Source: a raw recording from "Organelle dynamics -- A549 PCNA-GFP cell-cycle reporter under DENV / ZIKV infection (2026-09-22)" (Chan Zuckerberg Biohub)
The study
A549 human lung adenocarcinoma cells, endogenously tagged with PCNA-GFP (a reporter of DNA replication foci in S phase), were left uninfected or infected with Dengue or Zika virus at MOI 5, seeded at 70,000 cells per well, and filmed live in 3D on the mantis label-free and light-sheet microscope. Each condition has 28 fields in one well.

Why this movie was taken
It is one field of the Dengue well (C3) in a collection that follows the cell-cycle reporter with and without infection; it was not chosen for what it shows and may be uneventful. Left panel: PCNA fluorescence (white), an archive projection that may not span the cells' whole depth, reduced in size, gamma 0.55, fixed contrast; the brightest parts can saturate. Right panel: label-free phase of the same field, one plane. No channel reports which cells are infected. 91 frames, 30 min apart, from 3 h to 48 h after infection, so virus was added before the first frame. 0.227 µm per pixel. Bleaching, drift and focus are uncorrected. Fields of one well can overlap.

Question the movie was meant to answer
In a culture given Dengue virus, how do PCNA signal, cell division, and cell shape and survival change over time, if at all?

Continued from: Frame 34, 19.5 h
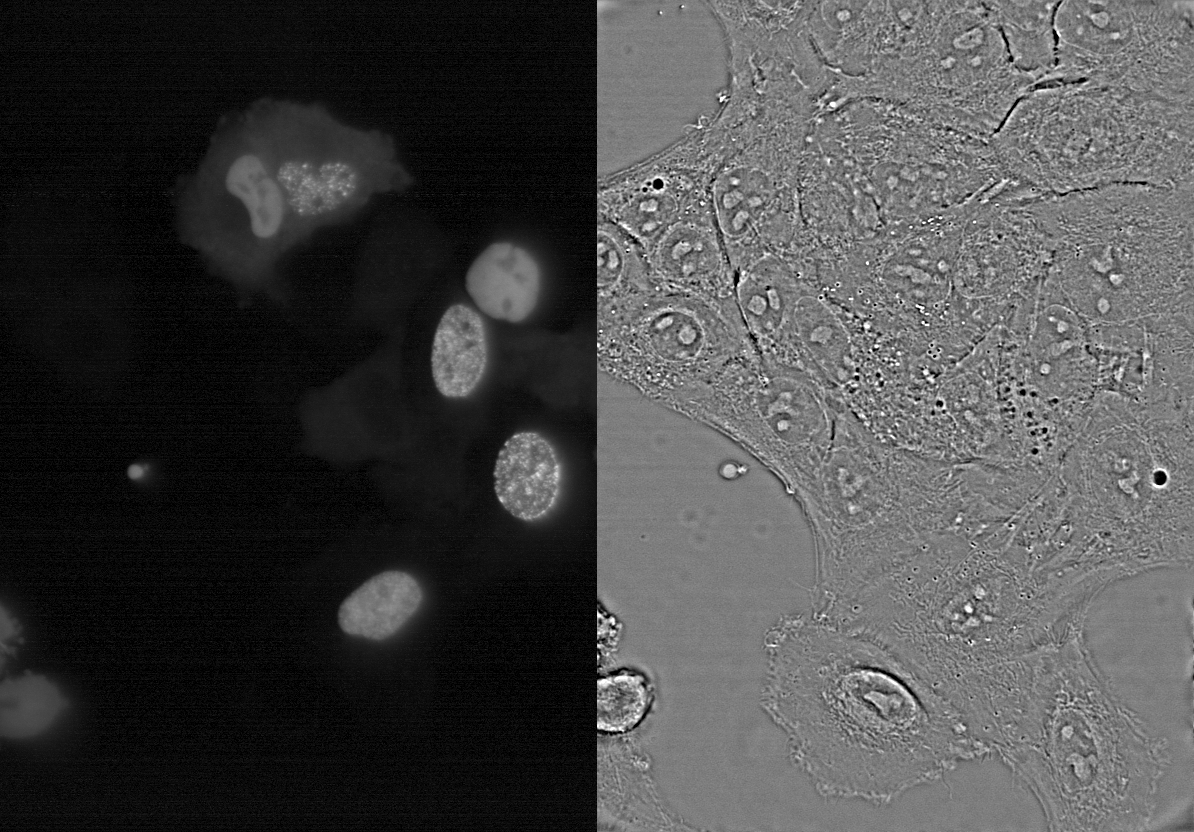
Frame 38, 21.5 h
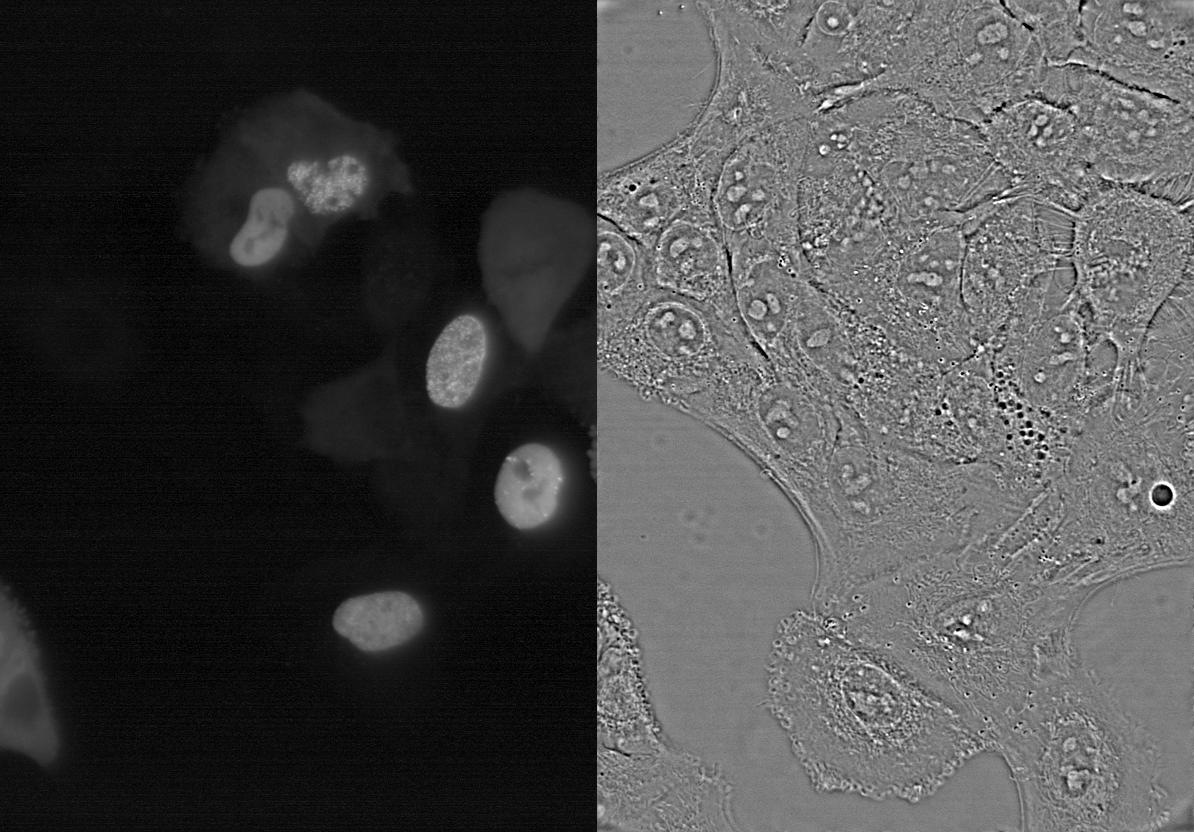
The cell that entered G2 at 18.5 h is now in mitosis. Its nucleus kept smooth PCNA through 21.0 h. By 21.5 h the envelope has broken down: PCNA fills the contracted cell at lower intensity, retraction fibres anchor its edge, and a faint dark band probably marks aligned chromosomes. G2 lasted about 2.5–3 h, again with no visible arrest.

The older cluster nucleus passes through late S. Its foci merge into fewer, much brighter ones by 21.0 h, as expected when heterochromatin replicates; by 21.5 h only a few peripheral foci remain over a bright diffuse pool. Most clamps therefore unloaded within about 30 min. It entered S by 10.5 h, so S took about 11 h. The replicating daughter of the 14 h mitosis stays in S while its sister's nucleus remains smooth. The lower daughter of the 3 h division keeps only faint grain and shows no late-S foci.

A PCNA-dark cell rounds at 20.0 h, cleaves by 20.5 h and leaves two nuclei by 21.0 h. The rounded bodies at the opposite edge have respread, supporting division. Between them and the margin, a small PCNA-bright nucleus appears by 21.5 h beside a larger dark region, so import is working in at least one of these cells.

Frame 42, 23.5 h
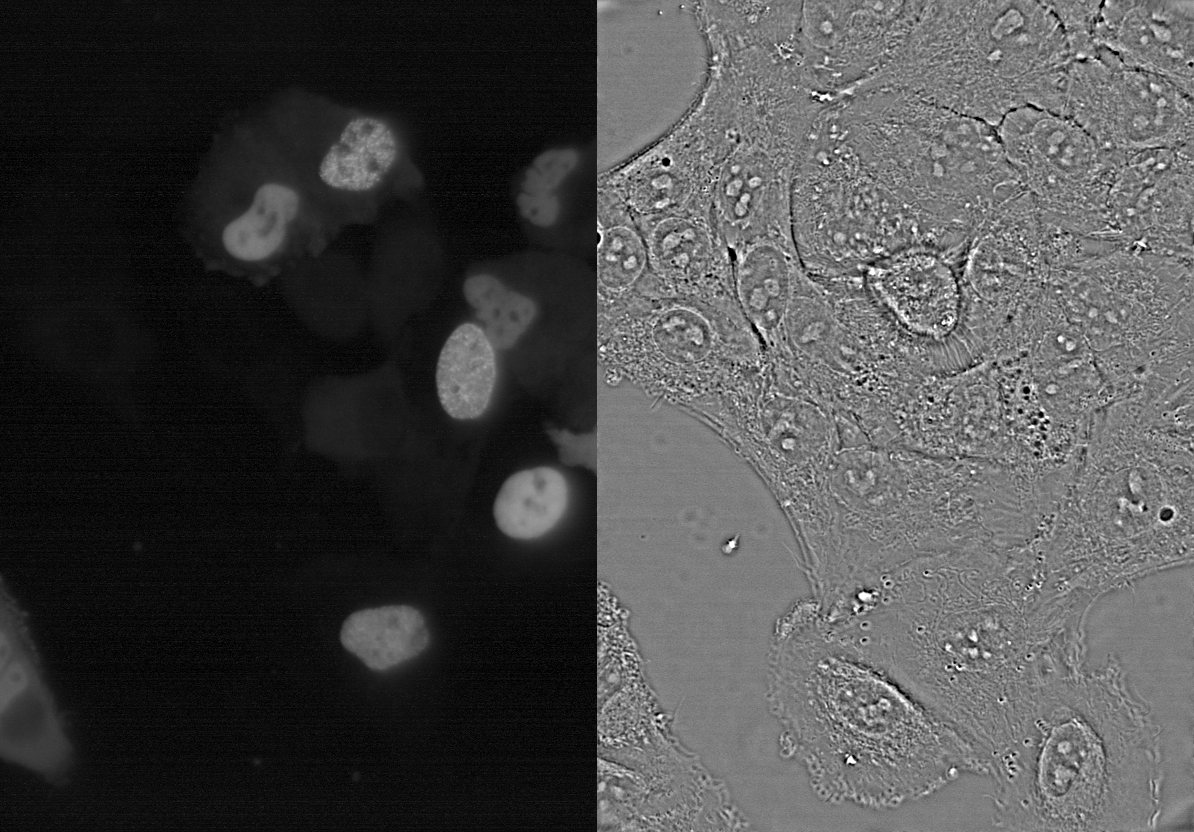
The cell in mitosis at 21.5 h divides within about 30 min. At 22.0 h two blebbing daughters, each with a chromatin bar, pull apart; by 22.5 h both have flattened and concentrated PCNA in smooth nuclei, so their envelopes have closed and import works. Both nuclei are oval at 22.5 h and become lobed by 23.0–23.5 h. As with the 3 h daughters, lobing develops after the nuclei re-form, which favours spreading forces over uneven envelope assembly and gives no sign of viral damage.

The older cluster nucleus loses nearly all its foci by 22.0 h and is smooth by 23.0 h, so it is now in G2. The neighbouring oval nucleus, the upper daughter of the 3 h division, is losing its focal pattern: its foci sink into a finer mesh between 21.0 and 23.5 h, at 7–9 h into S, without becoming few and large. This resembles her sister's earlier fading. The replicating daughter of the 14 h mitosis stays focal while its nucleus rounds out.

A nearly PCNA-dark cell rounds up at 23.5 h with dim PCNA throughout, probably in mitosis. In the edge cell, a PCNA-bright nucleus with a nucleolus sits beside the persistent dark region, which is therefore probably a separate compartment or inclusion. No death is evident.

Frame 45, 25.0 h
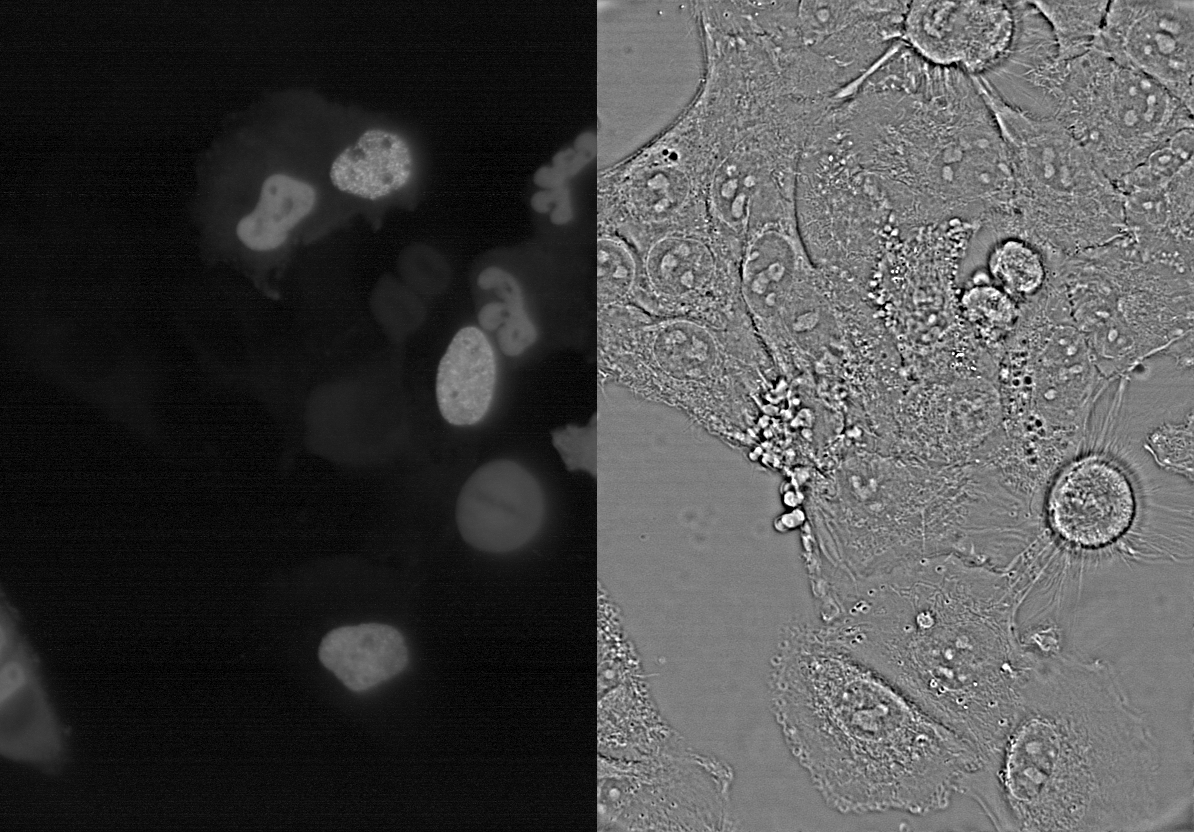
Mitosis is now running in several neighbouring cells, while one cell at the sheet's free edge is probably dying. The cluster cell in G2 keeps a smooth nucleus through 24.5 h, then by 25.0 h is a sphere on retraction fibres. PCNA fills it, and a dark band marks aligned chromosomes. G2 lasted about 2–3 h, as in the earlier cells. The dim cell that rounded at 23.5 h has two blebbing daughters at 24.0 h that respread with vacuolated margins by 24.5 h. Its neighbour then rounds and by 25.0 h is two daughters with dark chromatin bars. A PCNA-dark cell at the top also rounds.

At the free edge, a spread cell breaks into a cluster of refractile blebs within 30 min, with no nucleus visible. Apoptosis is likely, but viral, spontaneous or light-induced causes cannot be separated.

The recent daughters' nuclei lobe more deeply. The 14 h daughter remains clearly in S. The oval nucleus keeps fading toward faint grain, so whether it is still replicating is uncertain.

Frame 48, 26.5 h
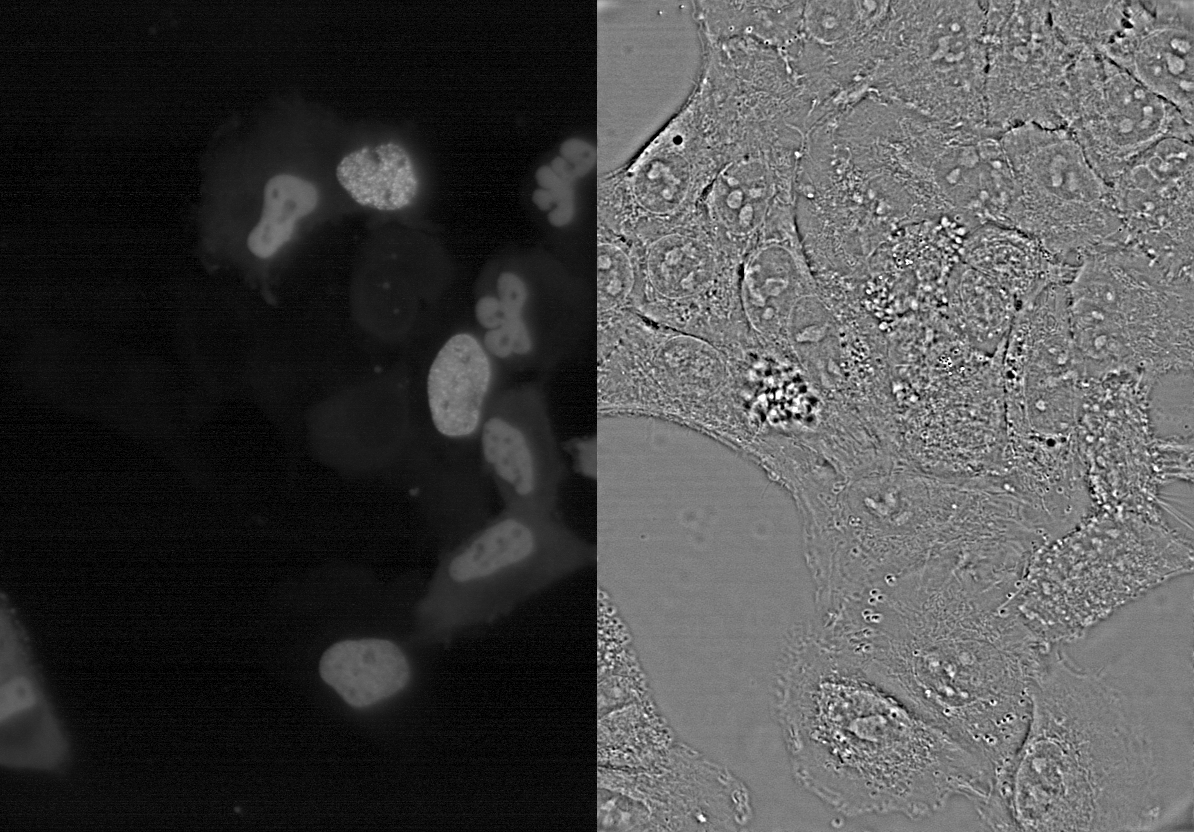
The cluster cell at metaphase at 25.0 h completes division, and by 25.5 h two ragged-edged daughters have spread and begun concentrating PCNA in their nuclei. By 26.5 h nucleoli are distinct and the nuclei have elongated with their cells, again suggesting that spreading shapes them after re-formation. The dim pair with chromatin bars has also flattened, and the rounded PCNA-dark cell respreads by 25.5 h, probably after dividing. Mitotic exit remains fast and intact.

The replicating 14 h daughter keeps distinct, medium-sized foci 7 h into S. Its sister stays smooth about 12 h after division, so their G1 lengths probably differ widely. The oval nucleus, the upper daughter of the 3 h division, entered S 12.5 h ago and now holds less than half the focal contrast it had at 21.0 h. The first cells' foci grew brighter before they vanished; this nucleus skips that stage, as did its sister, so both may have slowed or stopped replicating before late S.

The blebbed cell condenses into a compact remnant that does not respread, strengthening the case for death. Neighbours keep a continuous margin around it, but engulfment cannot be resolved.

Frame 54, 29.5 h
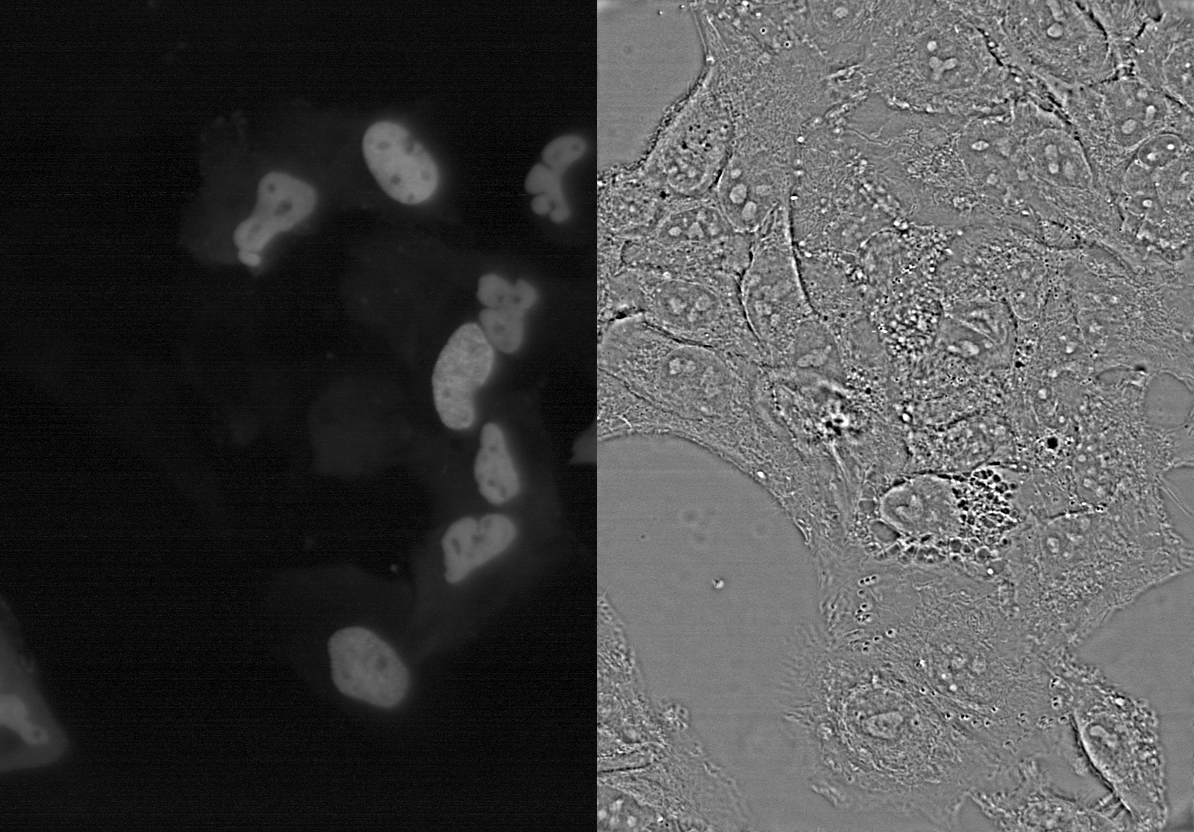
The replicating daughter of the 14 h mitosis stops replicating and enters a G2-like state. Its medium-sized foci fade over a diffuse pool between 27.0 and 28.0 h, and from 28.5 h smooth PCNA spares the nucleoli. Foci lasted about 9 h, but unlike the earlier finishers they never merged into few large ones, so S may have ended before late heterochromatin was copied, or that stage was too brief to catch. Its sister remains smooth and gains a nuclear bud by 29.0 h, perhaps a local herniation of the envelope. The oval nucleus becomes indented and keeps only faint grain, and her sister nearer the gap looks almost smooth; neither has entered mitosis.

Division continues in dim or dark cells: one by the upper free edge, a neighbour and a lower edge cell each round and split, then respread within about 30–60 min. A central cell rounds at 27.0 h and probably divides; one likely daughter then accumulates large vacuoles through 29.5 h. That outlasts ordinary respreading and suggests stress, though infection is unproven. The dying cell's blebbed remnant shrinks, perhaps cleared by neighbours.

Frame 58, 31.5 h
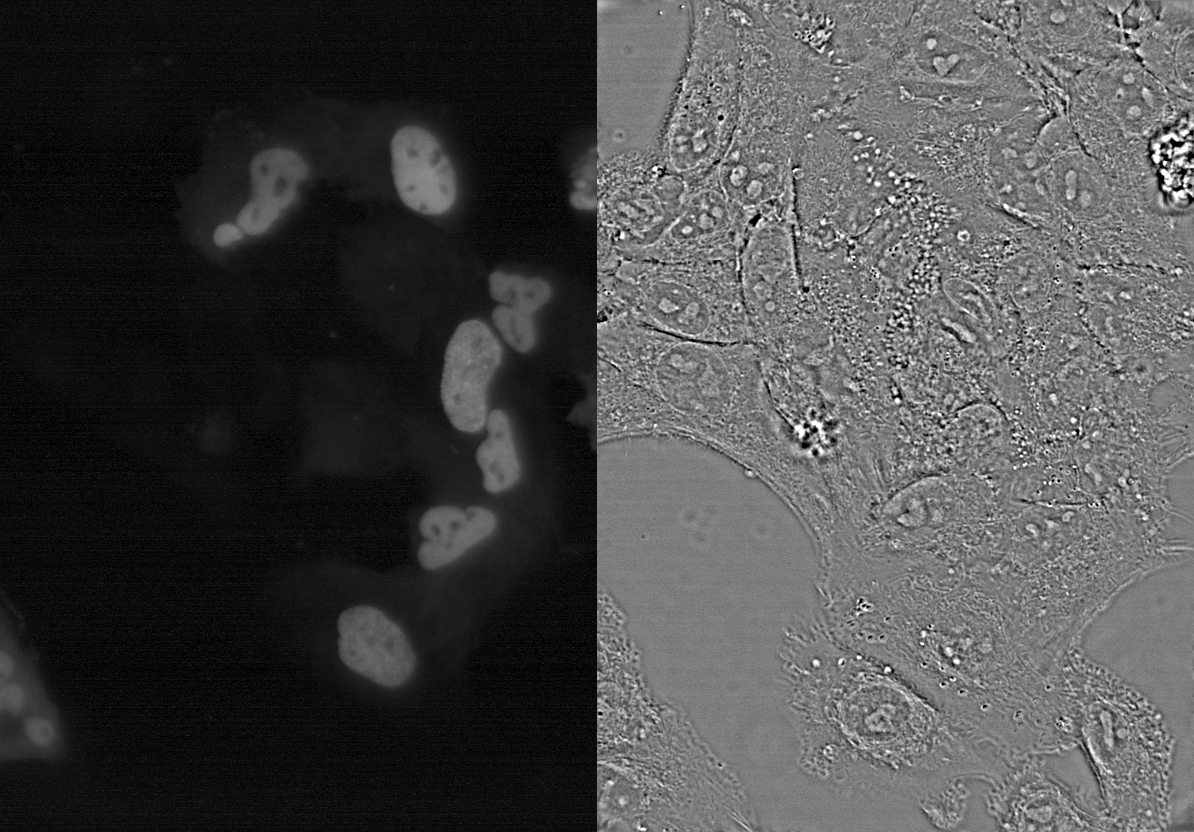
A PCNA-labelled cell beside the upper cluster, one daughter of the 22 h division, dies about 9 h after birth, probably by apoptosis. Its nucleus is smooth and lobed through 30.5 h; by 31.0 h it has broken into several PCNA-positive spheres as the cell blebs violently, and by 31.5 h the blebs have drawn into a compact mass. Lobing alone need not foretell death, since other lobed nuclei remain intact. Dengue could contribute at this stage, but spontaneous or light-induced death is equally possible.

The vacuolated cell loses its large vacuoles between 30.5 and 31.5 h while staying spread, so my stress reading now looks weaker: the change was reversible. The older blebbed remnant still persists, so clearance is unproven.

The non-replicating sister's nuclear bud rounds up on a narrowing neck, forming a probable micronucleus that still retains PCNA. Her sibling stays smooth about 3 h into a G2-like state, near the upper end of earlier cells. The indented nucleus keeps faint residual grain without late-S foci, which could mean stalled forks, repair-bound clamps or merely textured diffuse PCNA.

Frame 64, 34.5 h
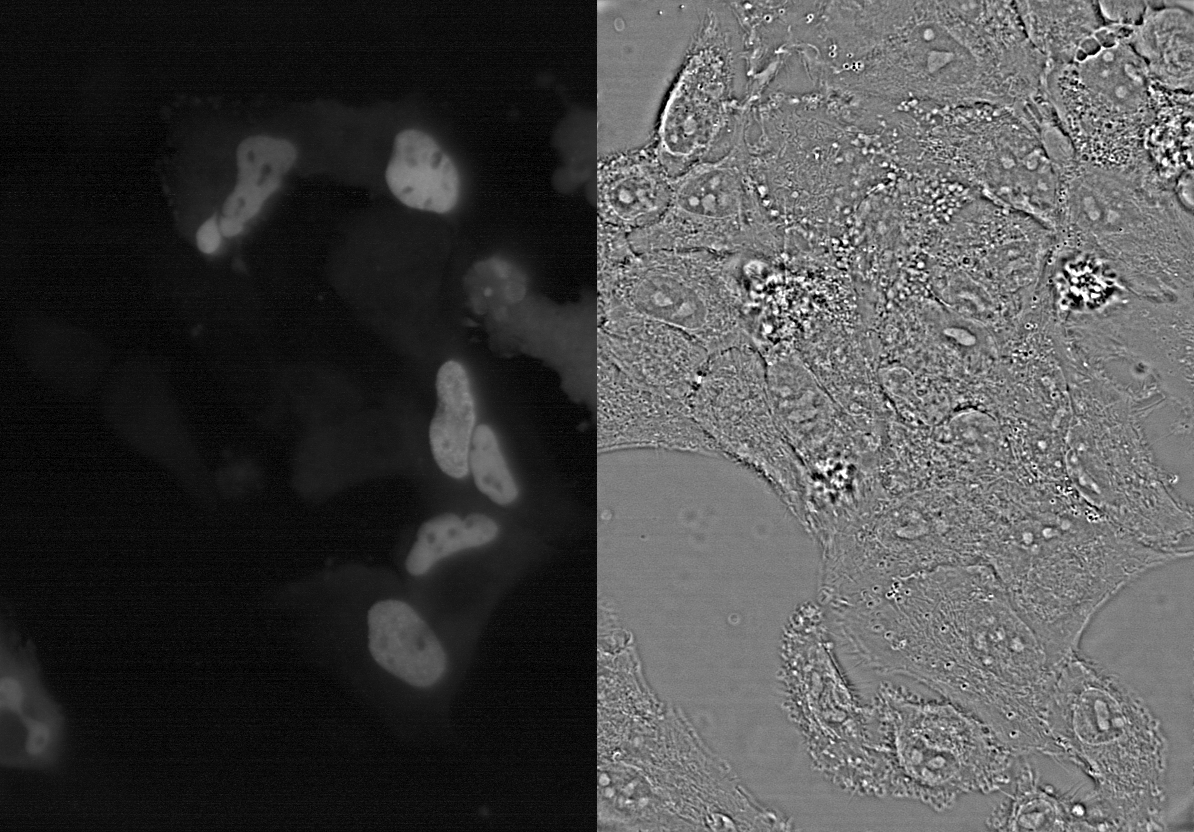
A second PCNA-labelled cell dies, with features of apoptosis. It is the sister of the cell that died at 31 h, so both daughters of the 22 h division die within about 1.5 h of each other. Its nucleus is lobed but smooth at 32.0 h, then by 32.5 h breaks into PCNA-positive spheres amid large blebs, and the body compacts over the next hour or so. By 34.5 h the fragments fade as a PCNA-filled cell reaches the remnant; leakage, degradation or early engulfment could explain that. A PCNA-dark cell in the sheet also becomes a blebbed mass by 34.5 h and is probably dying. The paired timing suggests a shared inherited state, whether infection, damage or other stress.

Division continues alongside: a PCNA-dark edge cell rounds by 32.5 h, cleaves by 33.0 h, and its daughters respread. Another, on the upper free edge, contracts at 34.0 h with a chromatin bar like a metaphase plate and has respread by 34.5 h.

The 14 h daughter that had replicated is still smooth about 6 h on, roughly twice earlier G2 durations, so a delay or checkpoint arrest is plausible. Its sister keeps the PCNA-bright micronucleus. The indented nucleus keeps faint grain 20 h after S entry and has not divided.

